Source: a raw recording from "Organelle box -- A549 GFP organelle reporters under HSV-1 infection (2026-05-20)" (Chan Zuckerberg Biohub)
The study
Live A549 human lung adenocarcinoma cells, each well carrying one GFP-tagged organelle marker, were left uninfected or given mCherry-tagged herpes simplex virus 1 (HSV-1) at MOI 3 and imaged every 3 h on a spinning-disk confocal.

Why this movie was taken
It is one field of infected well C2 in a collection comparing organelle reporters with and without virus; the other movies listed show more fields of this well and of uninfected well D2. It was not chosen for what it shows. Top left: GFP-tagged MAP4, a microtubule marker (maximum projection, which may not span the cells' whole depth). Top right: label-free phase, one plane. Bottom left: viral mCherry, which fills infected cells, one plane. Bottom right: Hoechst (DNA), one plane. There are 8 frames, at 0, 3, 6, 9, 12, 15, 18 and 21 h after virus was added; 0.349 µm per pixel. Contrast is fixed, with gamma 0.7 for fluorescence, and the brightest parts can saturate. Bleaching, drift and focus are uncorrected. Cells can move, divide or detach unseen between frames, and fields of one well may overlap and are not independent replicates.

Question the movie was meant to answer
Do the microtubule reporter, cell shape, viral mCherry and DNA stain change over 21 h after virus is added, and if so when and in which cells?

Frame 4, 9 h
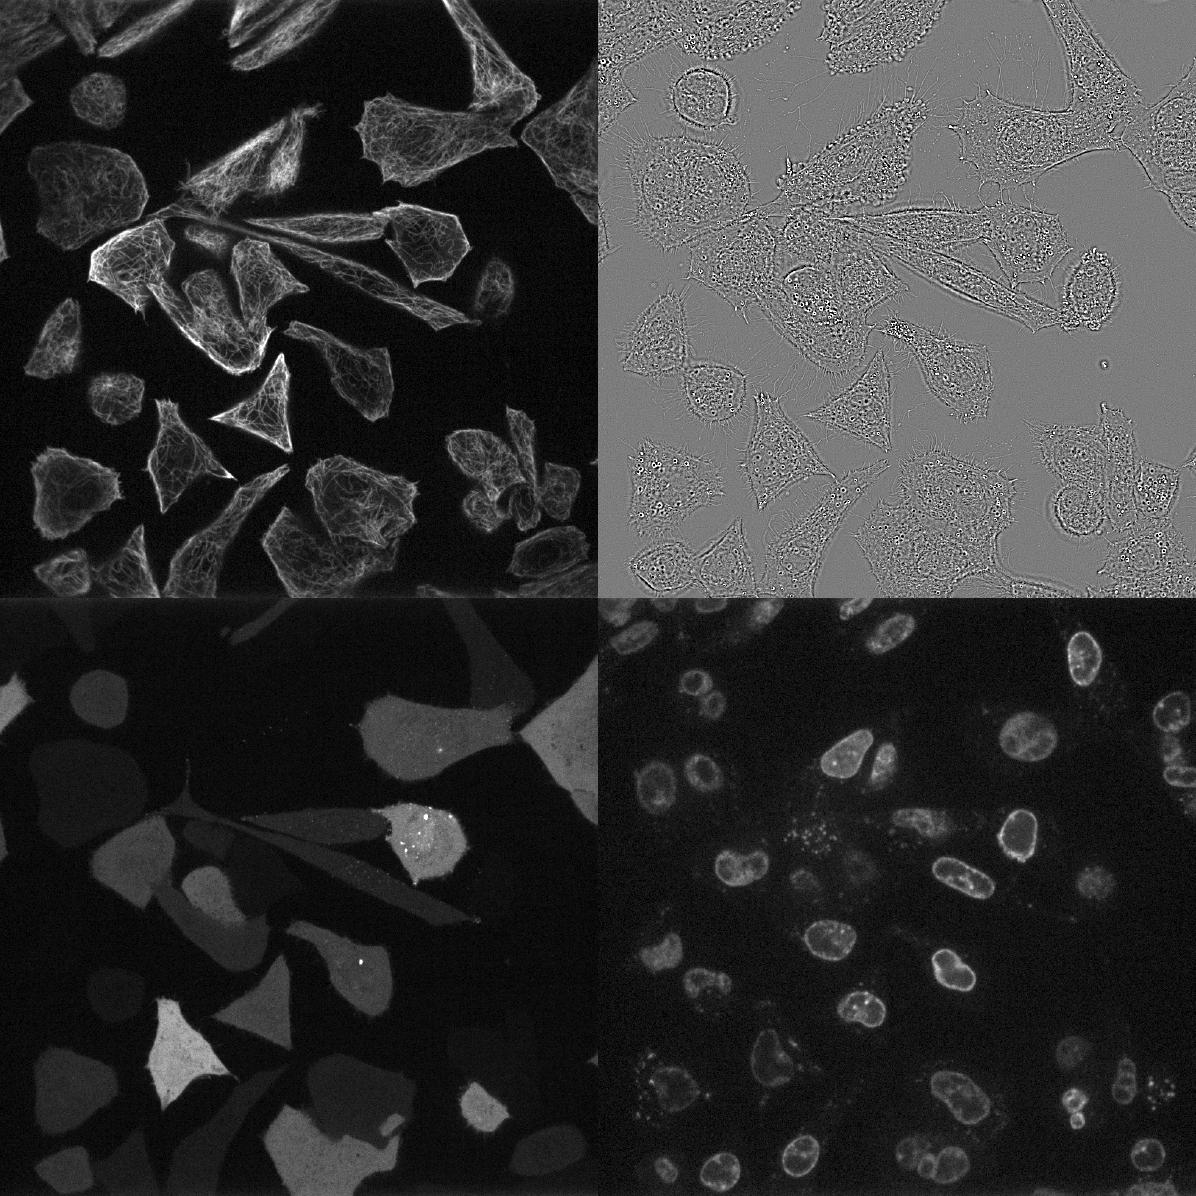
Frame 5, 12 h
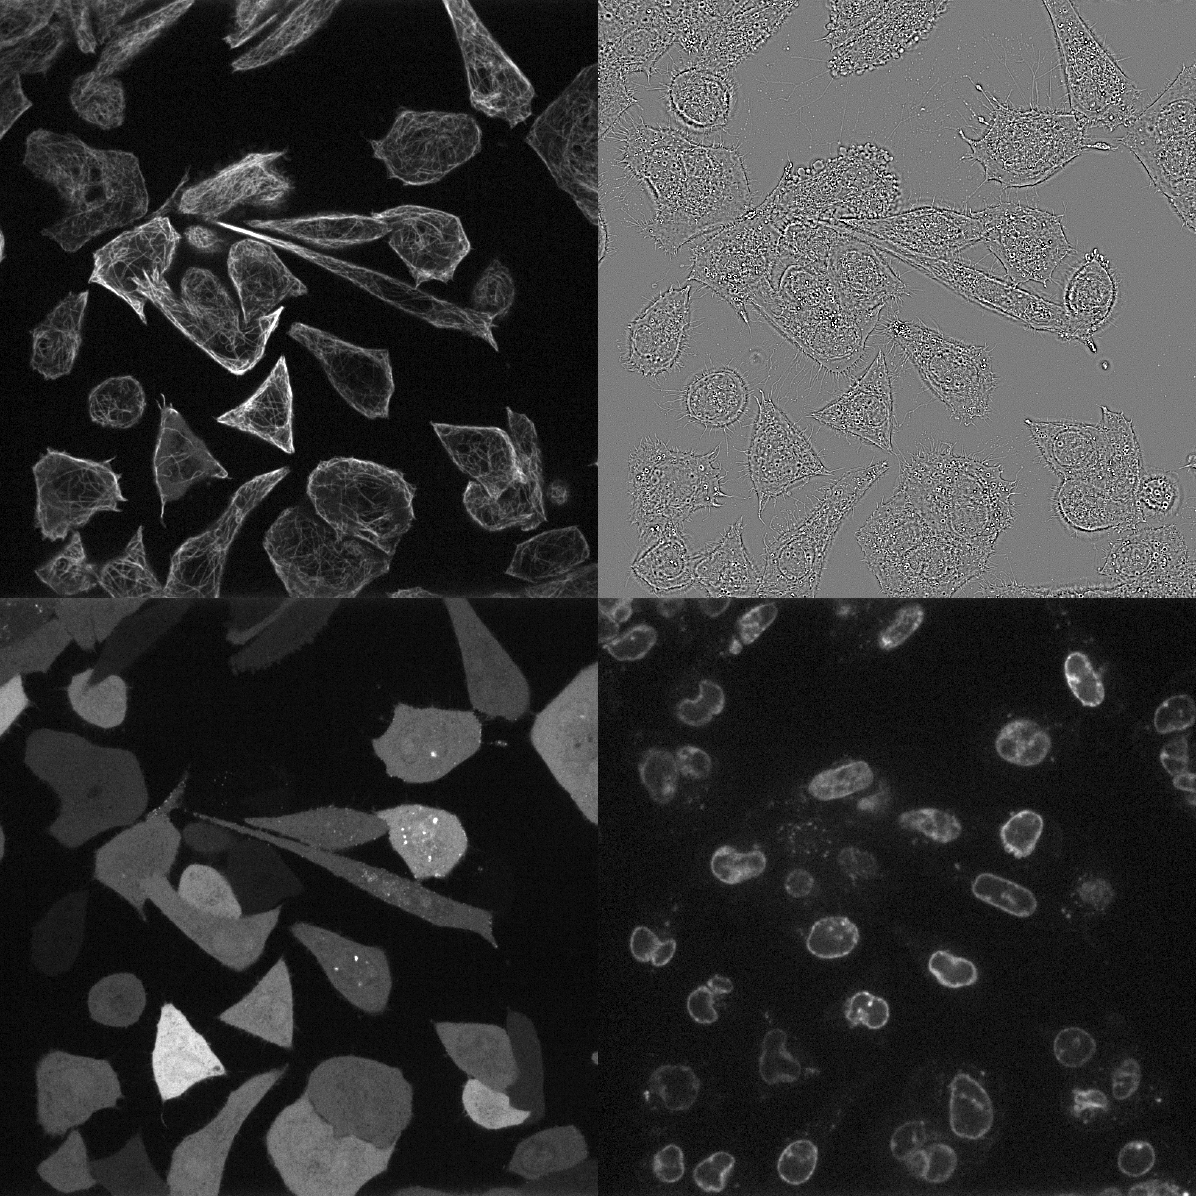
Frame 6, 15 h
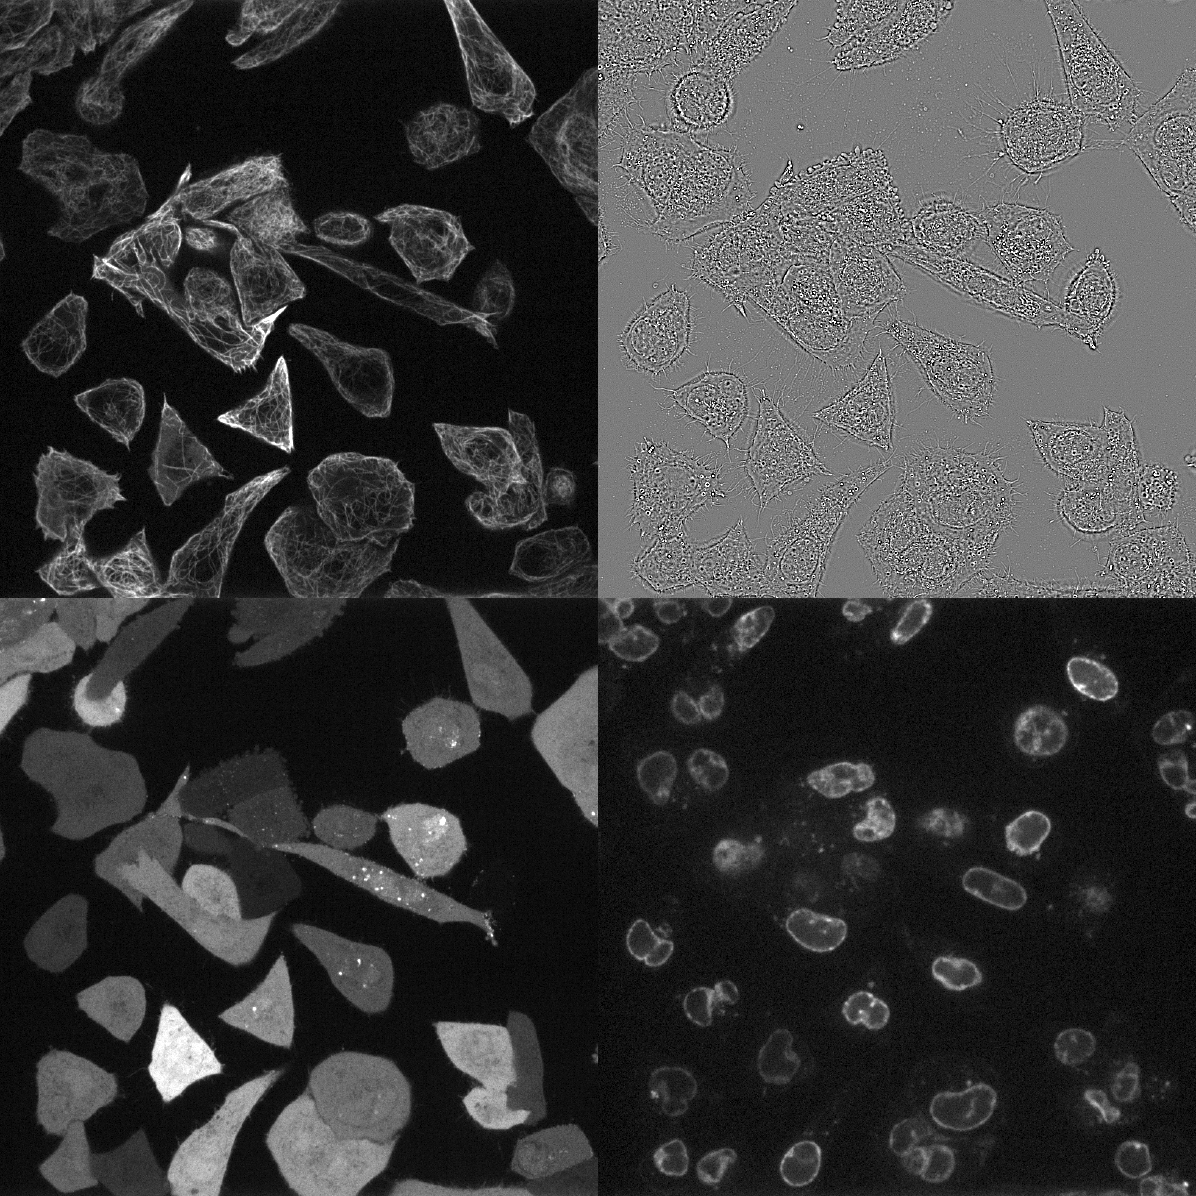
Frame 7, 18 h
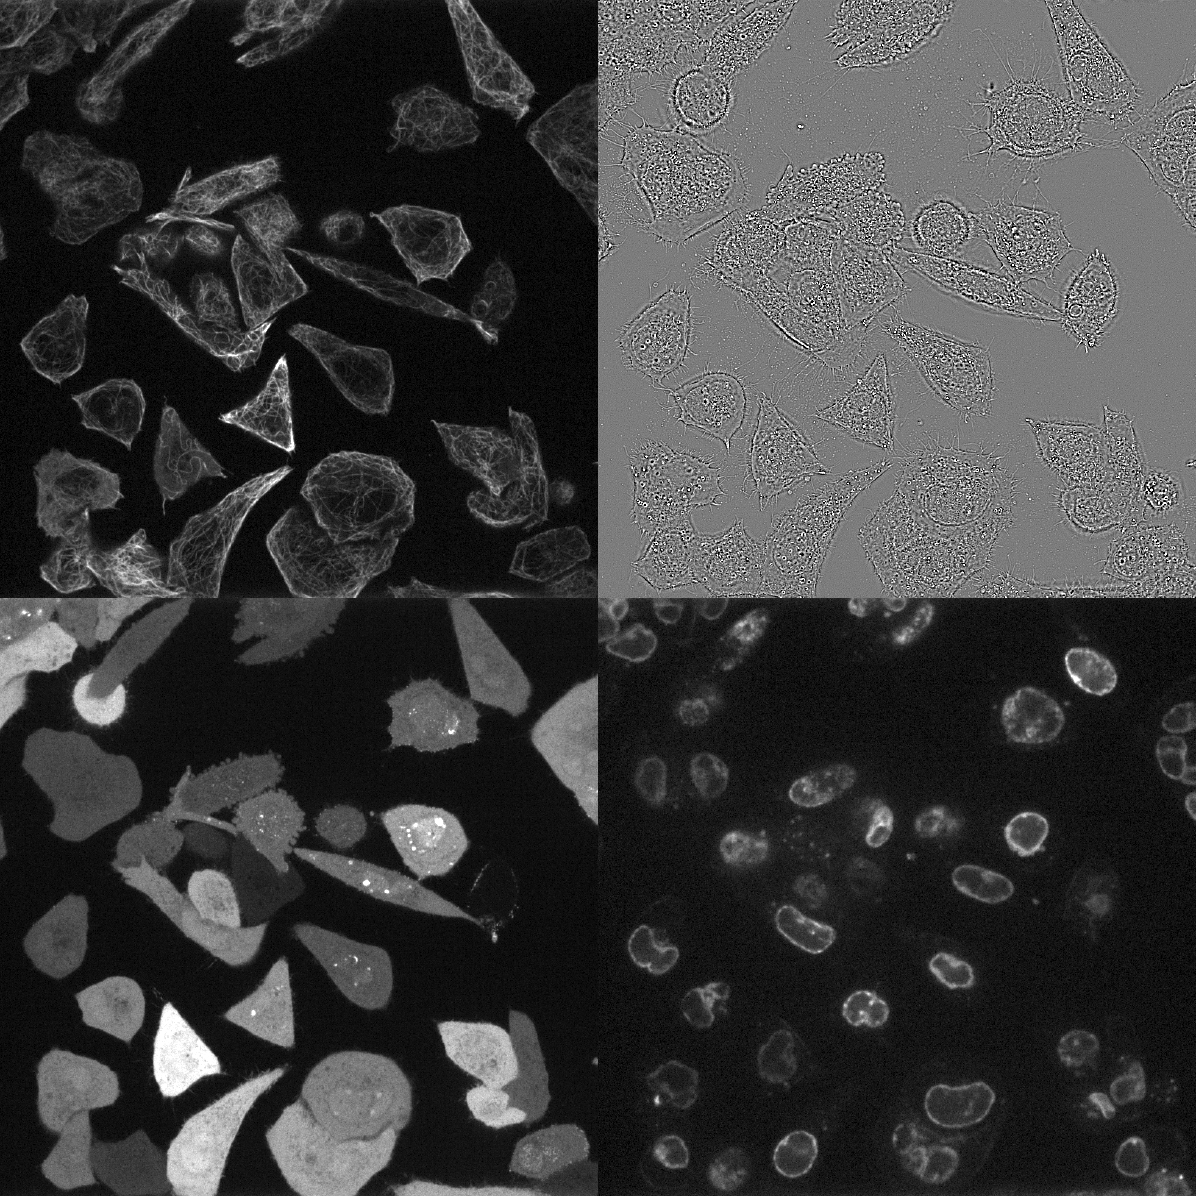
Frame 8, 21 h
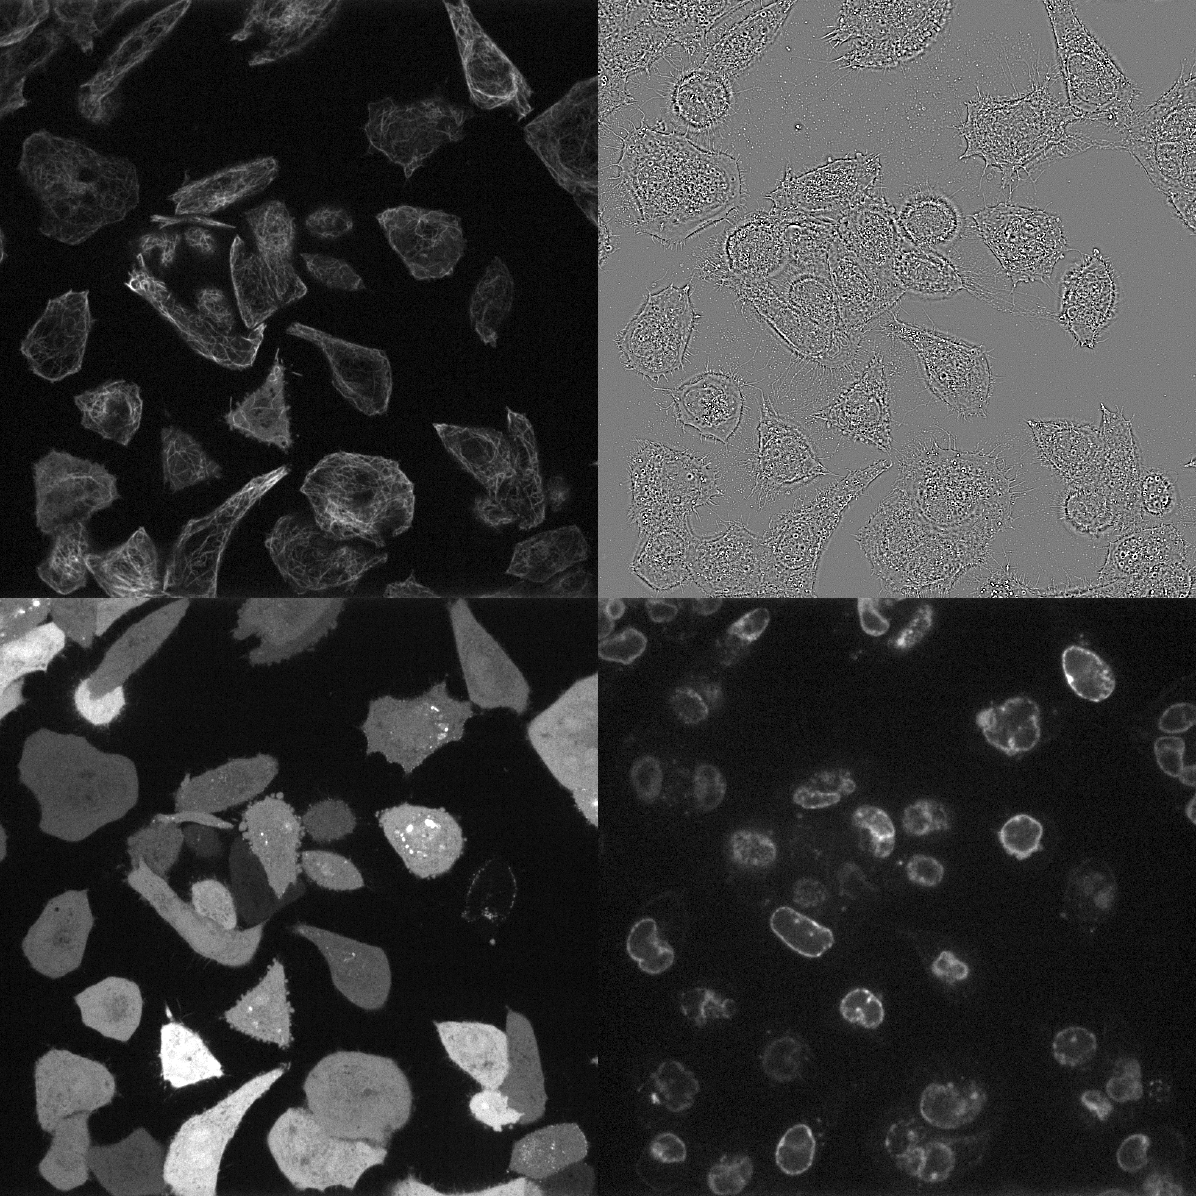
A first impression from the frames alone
GFP-MAP4 filament order fails cell by cell and does not follow viral mCherry level. Seen: GFP-MAP4 becomes mostly smooth haze in the angular cell at 12 h, in its broad neighbour by 18 h and in the triangular cell at 21 h. The tapered cell has strong mCherry but keeps crisp filaments, while the neighbour turns hazy at roughly a third of the brightest cell's mCherry. In the triangular cell the change fits within one 3 h interval after many hours of strong edge bundles. Inference: this may be a switch governed by viral stage, one viral product, or the cell's own MAP4 or tubulin state rather than by total viral expression. The haze could be polymer loss or MAP4 released from intact microtubules.

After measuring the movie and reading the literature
Microtubule marker turns hazy in some infected cells
In 5 (perhaps 6) of 13 hand-followed cells in one herpes-infected well, the tagged microtubule protein turned from threads to a cytoplasmic haze with a few leftover threads, while others with as much or more viral red signal kept their threads.

What could not be tested comes first. Tubulin was not imaged, the two uninfected movies opened are too dense and blurred to serve as a control, and nothing reports ICP0. Cause and mechanism are therefore inference.

What is seen. Of 13 cells followed by hand in two overlapping fields of one well, 5 clearly and 1 probably changed from a thread-like GFP-MAP4 pattern to a smooth haze with a few surviving filaments; 7 kept their threads to 21 h. The cells were picked partly because they were hazy, so 6 of 13 is not a frequency. The triangle's fine texture is 0.32-0.35 from 9 to 18 h and 0.17 at 21 h. The broad neighbour slides from 0.23 to 0.135 between 12 and 21 h. The angular cell falls from 0.28 to 0.215 and keeps several filaments. The tapered cell stays at 0.28-0.36 while mCherry reaches 0.77.

Measurements against this reading. Three filamentous cells give texture values as low as the angular cell, so the call rests on unblinded eye. Projected whole-cell GFP fell 38% in the triangle and 46% in the angular cell in the last interval, against 20% for the field, so this is not pure redistribution. The triangle blebs at 21 h, which fits injury. Two other C2 fields showed no clear case.

Could the data format produce it? GFP is a maximum projection: filaments dimmer than the soluble pool or outside the stack would be missed, and a thicker cell looks hazier. It would not erase bright edge bundles in one cell while neighbours stay crisp. mCherry is one plane, so its level is only a rough guide to viral expression, and the brightest cell nears saturation.

Relation to mCherry. At 21 h hazy cells span 0.28-0.98 and filamentous cells 0.20-0.77; three filamentous cells exceed the triangle. Lag after visible mCherry is about 3-15 h. Haze does not simply follow level or age in these 13, though the brightest cell is hazy and a weak link is possible. The automatic table showed none but missed most visible cases, so it is not counted. A switch is not established: only the triangle clearly holds for many hours and then changes.

Meaning and novelty. Loss of most microtubules, with MAP4 left free, is the best reading; MAP4 release alone and injury remain open. The nearest paper opened, PMC2882321, shows ICP0 dismantling microtubules and neighbouring infected cells in different states; PMC5850386 reviews such remodelling. What remains is live GFP-MAP4 haze in a few A549 cells and strong-mCherry cells that keep filaments: a new case of a known kind.

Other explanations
1. MAP4 released from largely intact microtubules, e.g. by phosphorylation (about 20%). For: MAP4 is the only label; its phosphorylation is tied to microtubule disassembly elsewhere (abstracts only). Against: some filaments stay sharply labelled, so release would have to be selective. Not excluded; needs tubulin.
2. Injury or death of individual cells (about 15%, may overlap with the main reading). For: triangle blebs and loses 38% of its GFP at 21 h; one C_2_6 cell blebs at its tip at 9 h; the angular cell shrinks. Against: the neighbour and the first C_2_6 cell stay spread and keep mCherry for hours.
3. Pre-existing cell state (about 5% alone). For: the angular cell, neighbour and first C_2_6 cell have dim nuclei with some cytoplasmic Hoechst specks before haze. Against: triangle and second C_2_6 cell have bright nuclei; cells were compared after haze was seen.
4. Focus, bleaching or display scaling: unlikely as main cause, since neighbours in the same frames are crisp.
5. Haze set by mCherry level: not supported by the 13 followed cells, too few to exclude a weak link; the brightest one is hazy.

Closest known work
Nearest: PMC2882321 (opened, passages), ICP0 dismantles microtubule networks in HSV-1-infected Vero cells. Same: infected cells lose the network, and in one plaque some infected cells keep it while others do not, following a viral stage (ICP0 moving to the cytoplasm). Differs: Vero, mainly fixed alpha-tubulin, globular tubulin bodies rather than smooth haze, no MAP4, no per-cell comparison with a viral reporter in the passages read. Left as new: live GFP-MAP4 haze with surviving filaments in a few A549 cells, and strongly mCherry-positive cells still filamentous at 21 h.
PMC5850386 (opened, passages): review; alphaherpesvirus microtubule remodelling is well documented, with loss and re-formation of the organising centre, late microtubules from dispersed sites and US3-linked stabilisation. No MAP4 passage returned.
PMC6570482 (not opened; abstract): single-cell HSV-1 infection is highly heterogeneous; not about microtubules.
PMC4352893 (not opened; abstract): MAP4 phosphorylation-dependent microtubule disassembly in endothelium; no virus.

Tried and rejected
Watershed segmentation merged or split cells. Percentile-floor and ridge measures separated cells poorly; the disc texture measure overlaps between groups too. An automatic nucleus-seeded table gave texture against mCherry rho 0.22, 0.22, 0.14, 0.04 at 12, 15, 18, 21 h (n 53, 66, 63, 61; p 0.07-0.76), and no significant link to Hoechst. At 21 h there was a weak link with GFP level (rho 0.26, p 0.046, uncorrected). It missed the hand-identified hazy cells in main and most in C_2_6, so its null is not counted. It and the smooth maps also flagged a dense cell in the central cluster (15-18 h), which I did not count as hazy. The tapered cell's 9 h GFP sum is invalid (merged mask). Possible filament return in the angular cell (0.19 to 0.21) and the second C_2_6 cell (0.18, 0.22, then 0.15 at 9, 12, 15 h) is too small to claim.

